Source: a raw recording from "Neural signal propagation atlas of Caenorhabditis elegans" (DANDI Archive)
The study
The authors activate single head neurons one at a time with a cell-sized two-photon spot, usually about every 30 s, while imaging calcium across the head, to map how activity passes between neurons and compare it with the anatomical wiring.

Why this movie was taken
It is one of many recordings (113 wild-type-background animals, up to 40 min each) made to build the atlas; this excerpt was not chosen for what it shows. The worm is an immobilized, awake L4 larva, strain AML462, with nuclear GCaMP6s (brighter = more calcium) and the light-activated actuator GUR-3/PRDX-2 in its neurons. Left: fluorescence; small spots are neuronal nuclei, much larger blobs probably not neurons. Right: change from the first 7 s, orange up, blue down, saturating at ±78%, each frame averaged with the one before. A ring marks the aim from 3 s before a pulse, red during it. Pulses: M4, 7.5-8.0 s (ring 40% from left, 22% from top of each panel); AIMR, 38.1-38.6 s (48%, 58%). 119 frames, 2 per second, 0-59.01 s; scale not recorded. Each frame is a maximum projection of about 25 planes, so depth is lost and nuclei can overlap. No motion or bleaching correction: movement gives paired orange and blue edges, and a flash only during a pulse can be laser artefact.

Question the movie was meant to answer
Does calcium change in the targeted neuron or elsewhere around each pulse and, if so, where, when and in which direction?

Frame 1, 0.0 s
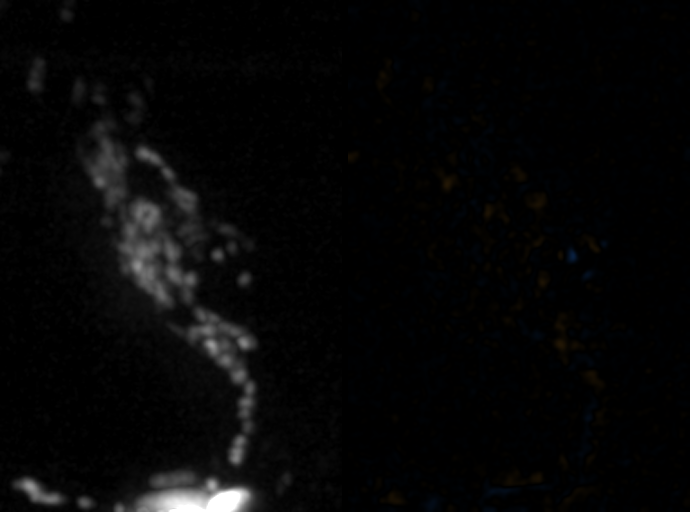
The film shows the head nervous system of an awake, immobilized L4 worm, each neuron marked at its nucleus by GCaMP6s. The anterior end is probably at the top. Nuclei crowd into the ganglia around the nerve ring and pharynx, and farther back a single file probably marks the retrovesicular ganglion running into the ventral nerve cord. The very bright mass behind them is probably non-neuronal.

*C. elegans* neurons signal largely by graded potentials. Depolarization opens calcium channels, driving transmitter and neuropeptide release, while gap junctions pass current directly. Nuclear calcium follows this with some delay.

GUR-3/PRDX-2 lets light depolarize a chosen cell, first M4, a pharyngeal motor neuron known to drive isthmus peristalsis, then AIMR, an interneuron of the ventral ganglion. The test is whether each target's calcium rises and whether other neurons follow by synapse, gap junction or diffusing peptide.

The network is now at unstimulated rest, before any aim or pulse. Calcium lies close to its baseline mean throughout, as expected inside the baseline window. A few ganglion nuclei are faintly above it, perhaps from spontaneous activity or early bleaching. The strongest drop, beside an isolated nucleus at the ganglion's edge, is paired with a small rise, so a slight shift of the worm is likelier than a calcium fall.

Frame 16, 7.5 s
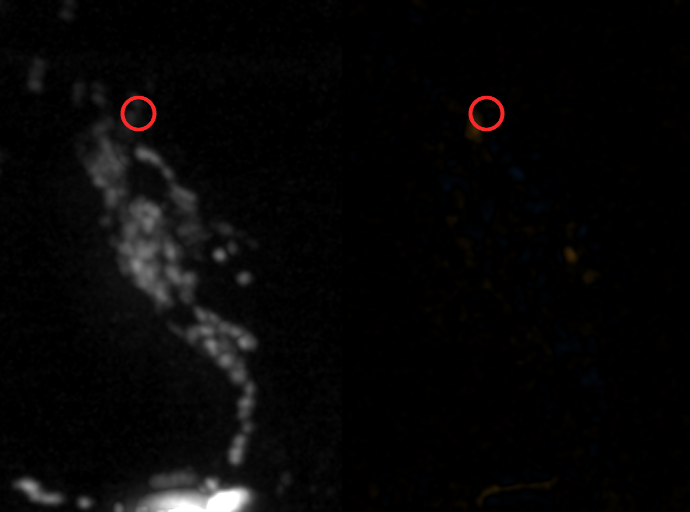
The head network stays mostly at rest until the end of this interval, when the light pulse aimed at M4 begins, but it is not silent. The more anterior of the two isolated nuclei at the ganglion's edge brightens by about half at 6.5 s and is still about a third up at pulse onset, without being displaced to match. This is probably spontaneous calcium activity, and no pulse can have caused it. A nucleus in the anterior ganglion goes the other way, from about a fifth above its mean in the first 2 s to about a fifth below it by 5-6 s, perhaps a spontaneous fall.

At pulse onset M4 shows no clear rise within the aim, and only a faint increase appears just behind it. This could be an early response, a neighbouring nucleus, a shift or laser light. In known GUR-3/PRDX-2 signalling, light probably acts through hydrogen peroxide to depolarize the cell. Calcium must then enter and reach the nucleus, so a delayed GCaMP6s signal is expected, and the frames after the pulse will be the real test.

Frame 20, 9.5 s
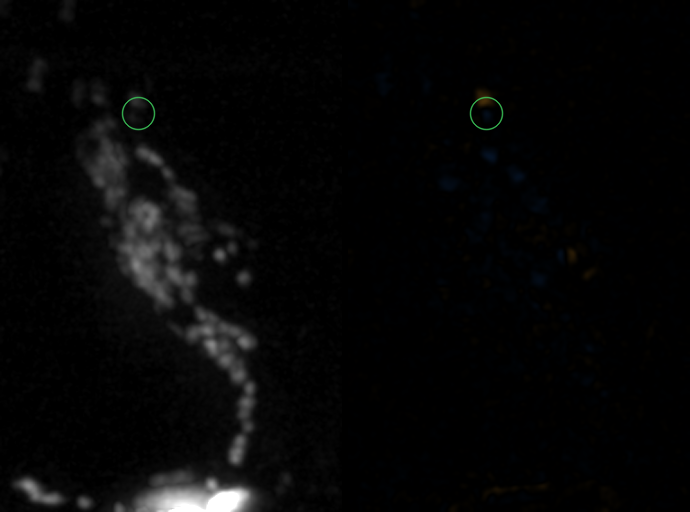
M4, or a nucleus beside it, may now be starting to respond. From 9.0 s, about 1 s after the pulse, calcium signal rises by about half at the anterior edge of the aim. It persists to 9.5 s, where a faint nucleus has become visible, and since the laser is off, this is not a direct light flash. A lag like this would fit depolarization by GUR-3/PRDX-2, calcium entry and slow nuclear GCaMP6s reporting. However, the aim's centre and rear dim by about a third over the same frames, so the nucleus may instead have shifted forward, perhaps with the pharynx. A sustained rise would favour activation.

The increase behind the aim is gone by 8.5 s, so it was not the start of a lasting response there.

No other neuron clearly rises after M4. Weak decreases in the anterior ganglion and adjoining strand mostly predate the pulse's end; one at the strand's tip, just behind the aim, begins around the pulse and is still slight. The anterior isolated edge nucleus sinks back almost to its mean, ending a rise that began before the pulse.

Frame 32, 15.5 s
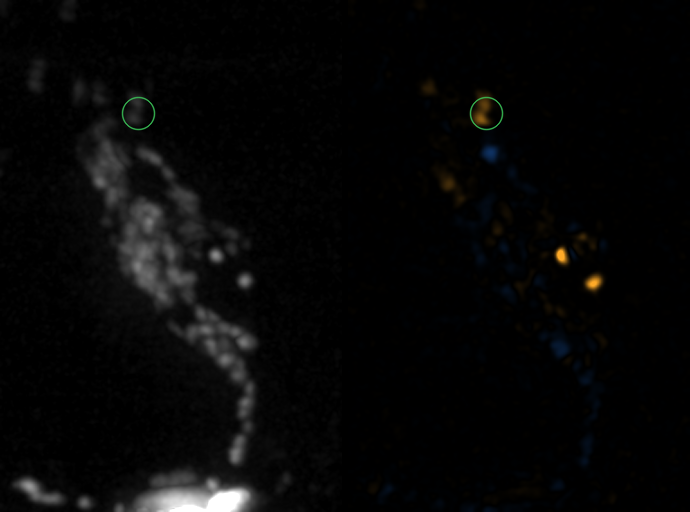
M4, or cells overlapping it, now shows a lasting calcium rise. The anterior patch roughly doubles by 10.5-11 s, and the posterior one, inside the aim, climbs from about 10 s to more than twice its baseline by 15.5 s, over 7 s after the pulse. The interior no longer dims, which weakens the forward-shift reading, and a slow build-up fits GUR-3/PRDX-2 depolarization and lagging nuclear GCaMP6s. Two patches rise, so a neighbour may be included.

The two isolated nuclei at the ganglion's edge become active. They rise from about 11.5 s, waver, then brighten strongly together by 15.5 s, the posterior one to nearly twice its baseline. Neither is displaced enough to explain this. Shared input, coupling or delayed peptide signalling from M4 could do it, but so could spontaneous activity, since the anterior one had already brightened before the pulse.

An anterior ganglion nucleus switches up at about 11 s, within a second or two of M4, and stays unevenly raised; it had stood about as high in the first 2 s, so it may only be returning to its earlier level. Calcium falls steadily at the strand's tip behind the aim, to almost half its baseline, and more weakly in the retrovesicular region. Inhibition and spontaneous decline are both possible.

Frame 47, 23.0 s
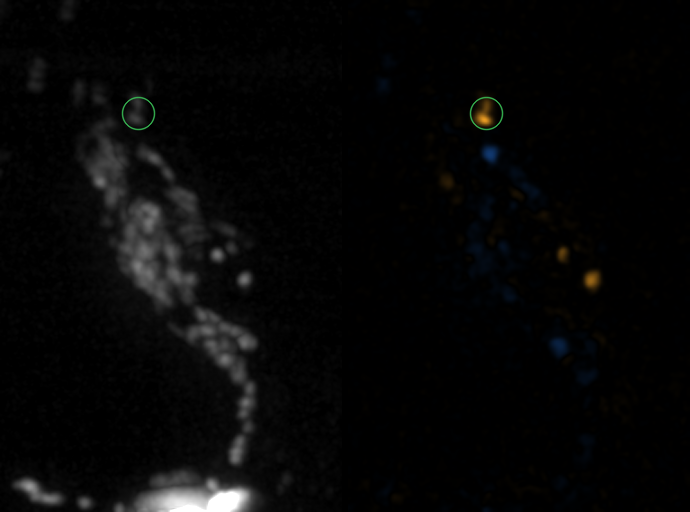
M4, or a cell overlapping it, now holds a high calcium state. The rise in the aim strengthens to about 18 s, then stays nearly level to 23 s, some 15 s after a half-second pulse. This fits activation that outlasts the light, perhaps because GUR-3/PRDX-2 signalling or M4's own depolarization persists and nuclear calcium clears slowly. The posterior of the two patches dominates, at more than three times its baseline, though the projection cannot show which is M4.

The two isolated edge nuclei reach their peak at about 17 s, then fall back unevenly but stay above baseline, so that peak was probably a bout of activity. The anterior one weakens most, while the posterior one holds, suggesting that they are not tightly coupled.

Calcium stays low at the strand's tip and in one retrovesicular spot. Because these decreases are steady, local and unpaired, reduced activity is likelier than jitter; whether M4 inhibits these cells or they quieted spontaneously cannot be settled from one pulse. The anterior ganglion nucleus flickers but on average stays about a fifth above baseline, so it too holds a raised state alongside M4.

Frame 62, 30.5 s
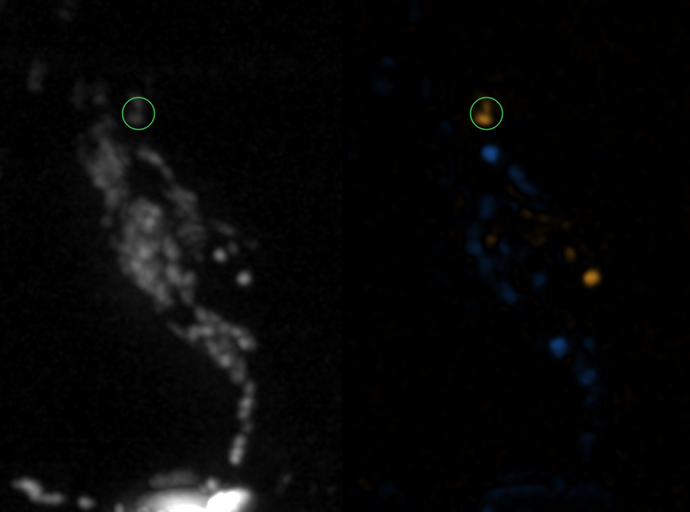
M4, or the cell overlapping it, now slowly comes down from its high calcium state. The rise in the aim weakens gradually to 30.5 s but remains well above baseline, over 22 s after the pulse. Slow repolarization and calcium clearance would fit, with bleaching perhaps contributing.

The two isolated edge nuclei go through a second bout of activity. Both brighten by 24.0-25.5 s; the anterior one then fades almost to baseline by 28-29 s, while the posterior one more than doubles by about 26 s, dips by 29 s and partly recovers. Paired edges around the anterior nucleus at 24.0 s show that movement contributes there, but the posterior gain is largely unpaired. Recurrence without a new pulse makes spontaneous activity or shared network input likelier than a direct M4 response at 15.5 s.

The anterior ganglion nucleus that had been raised since about 11 s drops below baseline at about 28 s, as the edge nuclei also fade, which suggests that these cells share a network state rather than each following M4. Calcium stays low at the strand's tip and retrovesicular spot. Weaker decreases now spread along the strand and main ganglion, so gradual bleaching or broad quieting is likelier there than targeted inhibition by M4.

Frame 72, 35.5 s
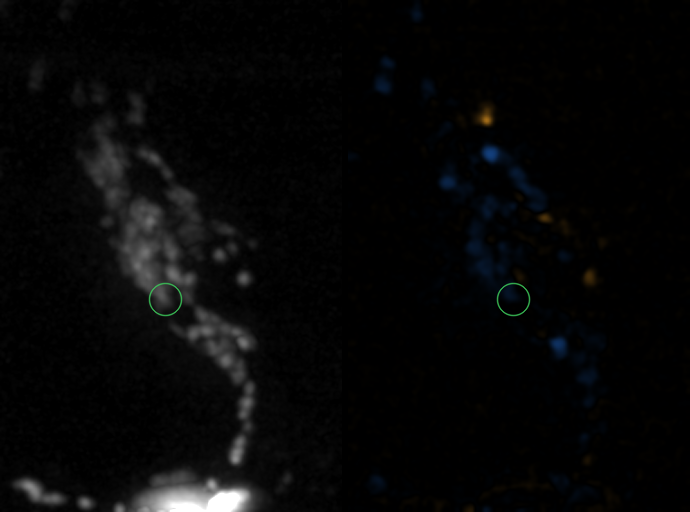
M4, or the cell overlapping it, still holds calcium above baseline at 35.5 s, more than 27 s after its pulse. The two patches in the aim now part: the posterior one has barely changed since 30.5 s, a plateau at roughly two and a half times its baseline, while the anterior one loses more than half of its remaining rise. They are therefore probably different cells, or one cell and its overlapping neighbour. The plateau favours lasting depolarization or very slow calcium clearance over a simple decay.

The isolated edge nuclei come out of their second bout. The posterior one loses much of its rise by 33.0 s, partly recovers at 34.5 s and is weak again by 35.5 s, while the anterior one returns to about baseline. With no pulse in this interval, spontaneous or network-driven activity remains likelier.

Calcium stays low at the strand's tip, now at less than half its baseline, and at the retrovesicular spot. The anterior ganglion nucleus that fell at 28 s keeps sinking, to more than a third below baseline. The tissue has shifted by only a small fraction of a nucleus, so drift could make the thin rise at the strand's posterior end but not losses of this size; reduced calcium, with some bleaching, is likelier.

AIMR is now targeted but not yet stimulated. Signal in its aim is already slightly below baseline, so any response must be judged from that level.

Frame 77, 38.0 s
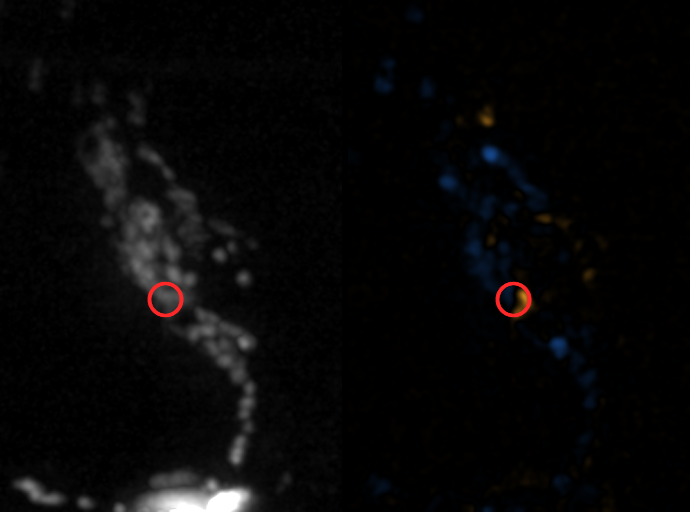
AIMR's pulse begins at the end of this interval, and signal jumps at 38.0 s on the side of the aim facing away from the main ganglion. Until 37.5 s that region showed no rise. So sudden a jump, forming a crescent that spills past the aim, could be laser light or excited fluorescence rather than AIMR calcium. GUR-3/PRDX-2 activation and nuclear calcium entry are expected to take longer, as the slow rise at M4 suggested. The half of the aim nearest the ganglion stays slightly below baseline, so the projection does not show which part is AIMR. Signal persisting after the pulse would favour activation.

A small spot inside the main ganglion rises weakly from about 36.5-37.0 s and remains. Because it precedes the light, AIMR cannot have caused it; spontaneous activity or a small shift is likelier.

M4, or its overlapping neighbour, remains elevated. The posterior isolated edge nucleus continues to fade, while the strand's tip and retrovesicular spot stay low.

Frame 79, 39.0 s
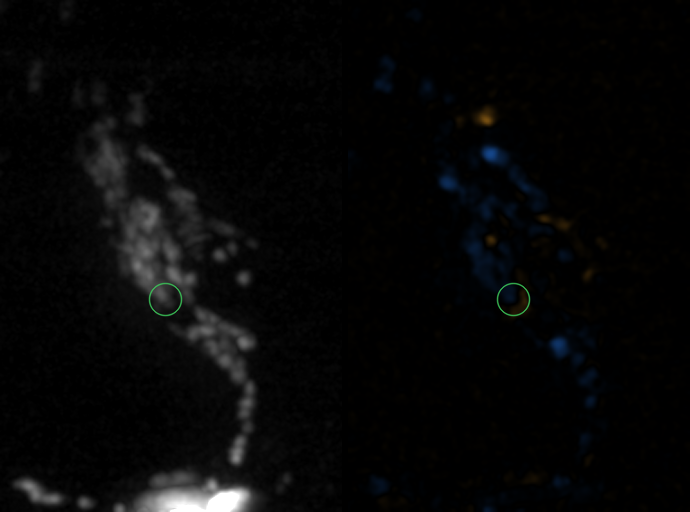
AIMR shows no calcium response yet. The signal at the outer side of its aim peaks at 38.5 s, then collapses to a faint crescent by 39.0 s, just after the light goes off. GCaMP6s in a nucleus normally takes seconds to clear, so a drop this fast points to laser light or excited fluorescence, as suspected at 38.0 s; averaging with the previous frame can explain the faint remainder. The half of the aim nearest the ganglion stays slightly below baseline. That does not mean the stimulation failed: at M4 the lasting rise took a second or more to emerge.

No other neuron clearly follows AIMR so far. One isolated edge nucleus dips slightly below baseline at 39.0 s, but a single frame cannot separate this from its earlier flicker and movement. The small spot in the main ganglion persists and sharpens a little, continuing a rise that began before the pulse. M4, or its overlapping neighbour, remains elevated, and the strand's tip and retrovesicular spot remain low.

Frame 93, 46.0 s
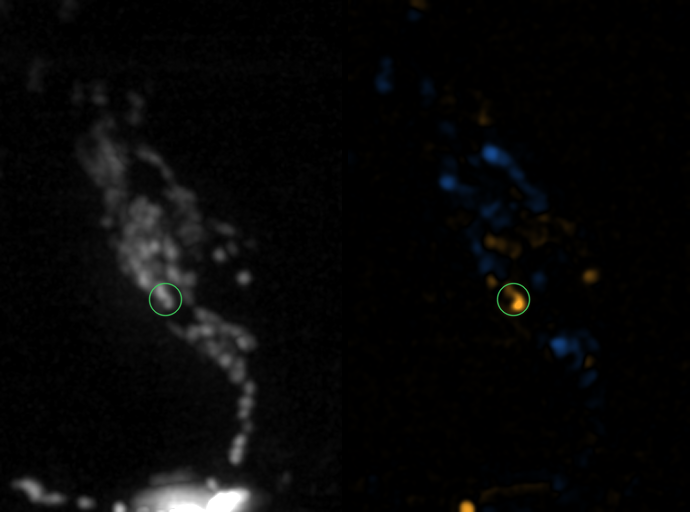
AIMR, or a cell overlapping it, now shows a clear calcium rise, but it does not rise alone. After the flash vanishes, the aim stays at or below baseline through 41.5 s. Signal then appears on its outer side at 42.0 s and reaches about three times baseline by 46.0 s, as a nucleus at the ganglion's posterior tip brightens. With the laser off for over 3 s, this cannot be direct light. A delayed, growing rise fits GUR-3/PRDX-2 depolarization followed by slow nuclear calcium entry.

Within about a second of 42 s, several other nuclei also begin to climb: one just in front of the aim, two in the main ganglion beside the spot that was already elevated, one far back in the ventral cord file, and one beside the bright posterior mass, which nearly doubles. Their neighbours keep their position and brightness, so neither drift nor a focus change explains so selective a set. No order can be resolved at this rate. AIMR may have recruited these cells quickly by synapse or peptide, or all of them, AIMR included, may have joined a spontaneous switch of network state. In other immobilized worms, motor command states do engage head ganglia and ventral cord together (PMC7014571).

A nucleus deeper in the main ganglion falls from about 43-44 s, as opposing cells do in such a switch. The posterior isolated nucleus rises again by 40.0 s, before this change. M4, or its neighbour, continues to decline.

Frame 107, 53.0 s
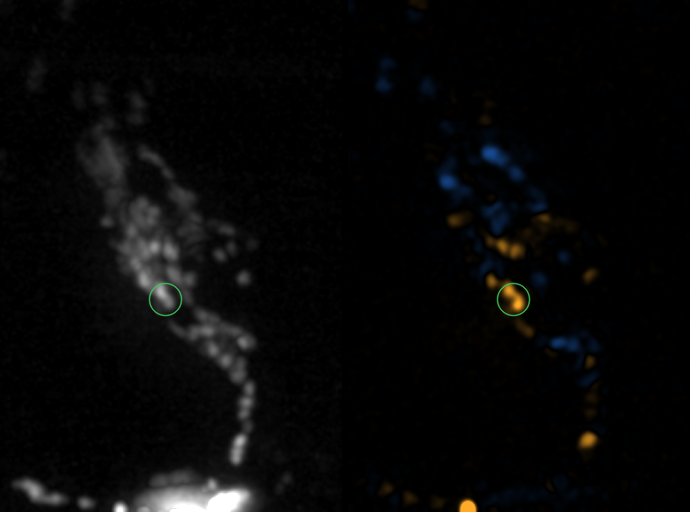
AIMR, or a nucleus overlapping it, now holds a high calcium state 15 s after its pulse. The rise nears its maximum by about 47 s and then levels off, while signal at the aim's anterior side keeps strengthening, so an adjoining cell may be included. As at M4, this fits lasting depolarization plus slow nuclear calcium clearance.

The cells that started up with AIMR stay up. The main ganglion row reaches about one and a half times its baseline, although one member rose before the pulse, and the nucleus beside the bright posterior mass continues to more than three times its baseline. The far ventral cord nucleus, probably a motor neuron, climbs more slowly, to nearly twice its baseline at 53 s, without a matching loss. Since it began rising at about 42 s with the others, it shows a slower build-up rather than a later relay. Meanwhile the nucleus deeper in the main ganglion sinks to about a third below baseline. A lasting, opposed change across head and cord looks like a change of motor circuit state, which AIMR's pulse may have triggered or merely preceded.

A narrow, wavering rise just behind AIMR also appears from 48.5 s. The retrovesicular decrease weakens a little, suggesting partial recovery or a shift, while the strand's tip stays low.

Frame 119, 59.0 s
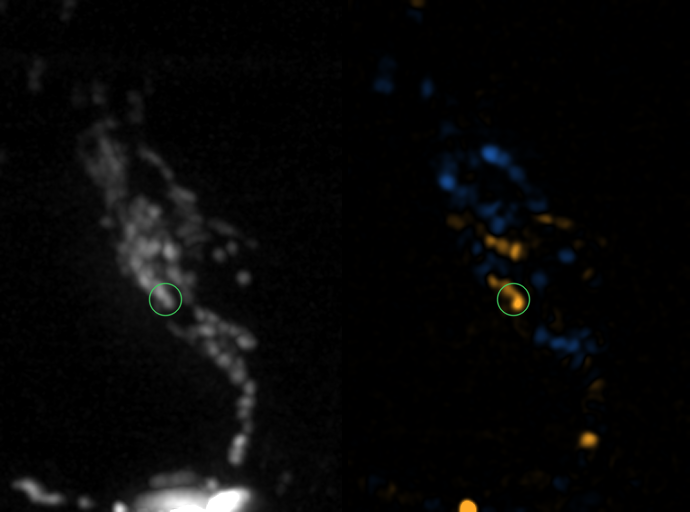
AIMR, or a cell overlapping it, is still in a high calcium state about 20 s after its half-second pulse. Both nuclei in the aim stay strongly elevated to 59 s, each a little below its level at 53 s, and lasting depolarization or slow nuclear calcium clearance would explain the persistence. M4's region, by contrast, is now only about a fifth above its baseline, so its long response is nearly over.

The far ventral cord nucleus stops climbing and plateaus at nearly twice its baseline, and the main ganglion row and the nucleus beside the bright posterior mass stay high, while the deeper ganglion nucleus remains low. The whole set therefore holds its new state together. Because it arose all at once, it may reflect recruitment by AIMR or a network switch that AIMR joined, and a single pulse cannot separate these.

At 55 and 59 s the posterior isolated nucleus dims, the narrow rise behind AIMR vanishes and the retrovesicular decrease widens, all together, and the anterior nucleus in the aim dips too, before partly reversing in between. Such synchrony across distant cells points to tissue movement or small changes in the depth sampled, so none of these dips should be read as calcium. The strand's tip and the anterior ganglion nucleus stay low, at less than half their baseline.

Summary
The worm's head neurons signal largely by graded voltage. Depolarization admits calcium and drives transmitter and peptide release, while gap junctions pass current. Nuclear GCaMP6s follows with delay. GUR-3/PRDX-2 lets light depolarize one chosen cell.

M4, or a cell overlapping it, began rising about 9-10 s, reached a high state near 18-23 s, declined slowly and was only about a fifth above baseline by 59 s. AIMR's aim flashed at 38.0-38.5 s, then lost that signal by 39.0 s, so the flash was probably laser light; brief flashes at the aim occur in other recordings of this dataset too. A separate rise began at 42.0 s, levelled off near 47 s and lasted to 59 s. Both targets thus probably responded late and for far longer than their half-second pulses.

Elsewhere, the strand's tip began to fall around M4's pulse and ended about two thirds below baseline. Two isolated edge nuclei had bouts peaking near 17 and 26 s, and an anterior ganglion nucleus was raised from about 11 to 28 s, then sank to less than half its baseline. At about 42 s, main ganglion nuclei, a far ventral cord nucleus and one beside the bright posterior mass began rising together with AIMR's aim, while another ganglion nucleus fell. Broad weak decreases suggest bleaching or quieting.

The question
Partly. Calcium probably rises in both targets: in M4's aim from about 9-10 s (15.5 s and 35.5 s frames) and in AIMR's from about 42 s (46.0 s and 59.0 s frames, compared with 39.0 s). Overlapping nuclei prevent certain identification.

Elsewhere, after M4's pulse the strand's tip falls (15.5-59.0 s), and the edge nuclei and an anterior ganglion nucleus rise (15.5 s frame). These rises are changes in brightness, not displacement, but one edge nucleus had already brightened at 6.5 s, so they cannot be credited to M4. About 3.5 s after AIMR's pulse, at least five other nuclei start upward within about a second of AIMR's own signal (46.0 s and 59.0 s frames); one main ganglion spot had stepped up near 36.5 s. Few nuclei made such rises between about 17 and 37 s, which suggests a link to the pulses, but comparable groups of rises also occur well away from pulses in other recordings. With one pulse per target and no unstimulated control, these changes show timing but do not establish propagation.

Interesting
First, M4's rise lasted more than 27 s but had largely ended by 59 s, while AIMR's was still high 20 s after its pulse. Persistence could come from lingering GUR-3/PRDX-2 signalling, the neuron's own depolarization or slow nuclear clearance. I am fairly sure of the persistence, unsure of the cause. Voltage imaging or cytoplasmic GCaMP, with varied pulse length, could separate these.

Second, the strand's tip fell by about two thirds, starting within about a second of M4's pulse, with too little movement to explain it. M4 secretes neuropeptides (PMC4256384), and peptides are thought to link the synaptically isolated pharynx to the rest of the nervous system (PMC7615469), so inhibition is possible; spontaneous quieting is too, since an anterior ganglion nucleus later fell almost as far without a pulse. Confidence is low to moderate. Repeated M4 pulses with sham pulses and *unc-31* mutants, which have impaired peptide release, would test this.

Third, the joint start at about 42 s, with cells in head and cord rising and at least one falling, looks like a switch of network state. In other immobilized worms, forward and reverse command states span head and ventral cord in this way (PMC7014571). AIMR, glutamatergic in hermaphrodites (PMC4769160), might have triggered it, or its apparent response might be part of a spontaneous switch. I am fairly sure of the joint timing, unsure of the cause. Identifying the cells with NeuroPAL and repeating AIMR pulses, with sham pulses, across a wider field would help.

